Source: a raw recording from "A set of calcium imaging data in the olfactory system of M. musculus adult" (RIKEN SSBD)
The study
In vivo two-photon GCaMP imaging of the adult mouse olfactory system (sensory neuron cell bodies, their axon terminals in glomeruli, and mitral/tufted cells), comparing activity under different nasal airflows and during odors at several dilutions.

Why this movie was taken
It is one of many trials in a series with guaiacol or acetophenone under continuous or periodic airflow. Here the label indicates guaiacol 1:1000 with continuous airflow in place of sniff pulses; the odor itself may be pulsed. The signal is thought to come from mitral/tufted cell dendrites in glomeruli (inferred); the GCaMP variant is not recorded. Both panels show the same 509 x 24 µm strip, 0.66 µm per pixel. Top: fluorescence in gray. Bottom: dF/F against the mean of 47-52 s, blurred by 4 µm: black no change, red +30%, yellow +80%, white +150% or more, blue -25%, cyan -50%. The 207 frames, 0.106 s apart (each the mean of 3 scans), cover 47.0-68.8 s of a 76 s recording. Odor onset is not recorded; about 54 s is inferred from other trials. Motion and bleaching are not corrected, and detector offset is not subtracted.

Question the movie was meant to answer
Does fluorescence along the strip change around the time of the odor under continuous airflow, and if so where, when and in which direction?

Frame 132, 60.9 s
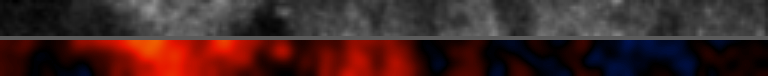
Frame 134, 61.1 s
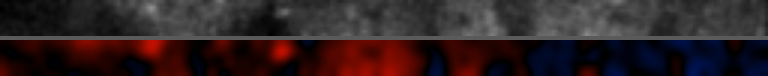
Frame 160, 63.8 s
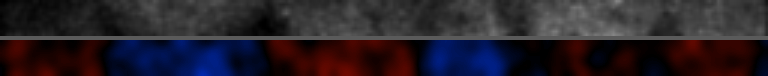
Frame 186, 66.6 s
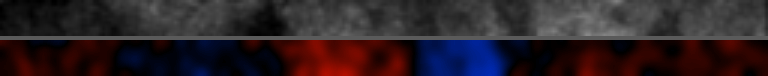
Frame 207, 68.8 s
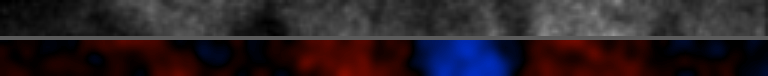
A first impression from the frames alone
Delayed, deepening, long-lasting suppression follows adapted excitation. This glomerulus is excited at first (up to about 62%), declines to about 12% over ten pulses, and is still slightly positive just after the last volley. It then sinks from about 62 s to about -15% and has not recovered by 68.8 s. The suppression starts late and keeps deepening after its neighbours have returned toward rest. Simple after-hyperpolarisation or odor-locked lateral inhibition should be largest near offset. A slow process, such as lasting presynaptic inhibition, receptor adaptation that removes airflow-driven input, or metabotropic modulation, would fit better. The notes report the same drop in a repeat trial.

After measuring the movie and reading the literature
Responses to air fade after a smell
In one mouse's smell center, a unit excited by guaiacol then stayed below its resting level in 4 of 4 trials, and in both trials with pulsed air its response to each air pulse was more than halved just after the odor and had partly returned within about six seconds.

Two limits come first. Nothing here records the input to these dendrites, and no blank trial was available. Also, simple unmasking of a decline under way during the odor fails in continuous airflow: extrapolation predicts +7% in movie 85, where -24% is seen, and -7 to -10% in 86, where about -30% is seen.

The drop is real. The intermediate glomerulus is excited by guaiacol, wanes during the odor, crosses rest at about 61.9 s and settles near -24% (about -13% in the lower panel, whose dark level is not removed) by 66 s, without recovering in the file. It does not deepen further after 66 s. The tissue stays registered, its texture is kept and scaled down, and neighbors do not dim. A lasting drop occurs in 4 of 4 guaiacol movies and not in the one acetophenone movie, which shows only a brief -15% dip here.

The periodic-airflow movies show more. In 2 of 2, this glomerulus's response to each air pulse falls to 0.40-0.46 of its earlier size just after the odor and returns to 0.66-0.71 by the end. The mean is below rest already during the odor. So in these trials suppression is not late. Of six regions in the strip, two lose more than half of the sniff response (this one and the big one); the early glomerulus, also excited, loses none, so the air stimulus had not failed. The suppressed patch loses a quarter to a third without having been excited, so the effect is not strictly confined to excited glomeruli.

The reading I favor, at about 0.55, is a lasting loss of airflow-driven response. That is seen under periodic flow; that it causes the drop under continuous flow is inferred. The big glomerulus weakens the link: it loses more of its sniff response yet recovers quickly under continuous flow. Dendritic inhibition and odor lingering in the nose remain open, and the 37-63 ms delay of the sniff response shows that more than gain changes.

Processing is unlikely to create it. There is no projection; three-scan averaging treats 1.67 Hz alike before and after; amplitude ratios do not depend on dark level; this glomerulus is not clipped in movie 85. The excerpt ends at 68.8 s, so full recovery is unseen.

The nearest paper opened, PMC8059884, ties mitral/tufted suppression to reduced glutamate. What I did not find in print is glomerulus-dependent loss and return of the clean-air sniff response after odor; the likely source paper and Patterson et al. 2013 could not be read. Measuring sniff amplitude after odor in this dataset's receptor-axon recordings would show whether the change lies at the input.

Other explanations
1. Inhibition or afterhyperpolarization of M/T dendrites with an output threshold, 0.3. For: floor and peaks both fall; a threshold would shrink the sniff response. Against: at the same mean the amplitude differs with time (87: mean 0.66, amplitude 0.14 at 63.4 s, 0.16 at 65.8 s; 88: mean 0.63, 0.13 at 62.5 s by interpolation, 0.17-0.18 at 65.8-66.4 s), though leftover odor calcium could raise the early mean.
2. Odor lingering in the nose after offset, acting on receptors or inhibition, 0.15, overlaps with the above. For: slow fall after offset, sniff response delayed by 22-38 degrees (about 37-63 ms). Against: early glomerulus modulation is unchanged at once. Not testable without an odor trace.
3. Odor-locked lateral inhibition alone, under 0.1. Against: the patch suppressed during odor recovers while this one deepens.
4. Elevated resting activity before odor rather than suppression after, about 0.1. For: baseline of this ROI is 0.206, 0.270, 0.343, 0.343 in movies 85-88 while the suppressed patch stays 0.243-0.249. It fits loss of ongoing drive, too.
5. Drift, focus or bleaching, under 0.03.

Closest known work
Nearest: PMC8059884 (opened in passages). Same: M/T glomerular calcium suppression, nearly always with reduced glutamate, attributed to reduced drive. It reports that presynaptic inhibition contributes little to OSN-terminal dynamics. Differs: suppression measured up to 0.5 s after odor; loss of airflow modulation after odor is not in the passages read. Left as new: the post-odor loss and gradual return of the clean-air sniff response in some glomeruli.
PMC4585128 (opened): 30-s odor reduces later odor responses for minutes, mainly peripheral. Differs: tests odor, not airflow, responses.
PMC13116878 (opened): resting glomerular activity depends on airflow and OSN firing. Differs: no undershoot after brief odor in passages read.
PMC8369031 (opened): review of adaptation; cites Patterson et al. 2013 on post-odor 'afterimage', which I could not open and may contain lasting suppression.
PMC7198493 (opened): OSNs lacking OMP are silenced by repeated odor or mechanical puffs; a cellular precedent only.
PMC5719977, PMC3610170, PMC6597857, PMC7378796, opened in passages: adaptation, habituating sniff responses and suppression; none of the passages shows this.

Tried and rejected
Drift and focus tests were negative; the first registration call failed on a software argument. Against my reading: odor-only exponential fits fail for 85/86; fits over the whole decline leave structured residuals; the sniff response is delayed by 22-38 degrees, so it is not a pure gain change; in the big glomerulus the sniff response in periodic airflow falls to 0.25-0.29 yet in continuous airflow the mean falls only 13-16% and returns within about 3-5 s, so modulation loss does not predict the size of the continuous drop; the suppressed patch loses modulation without excitation; acetophenone gives a brief -15% dip here and lasting undershoots elsewhere in the strip (far left -43 to -55%), so lasting undershoots are not special to this glomerulus. Mean keeps falling to about 63-65 s while sniff amplitude is flat or rising. Sniff amplitude during odor was not used because odor responses share the rhythm.

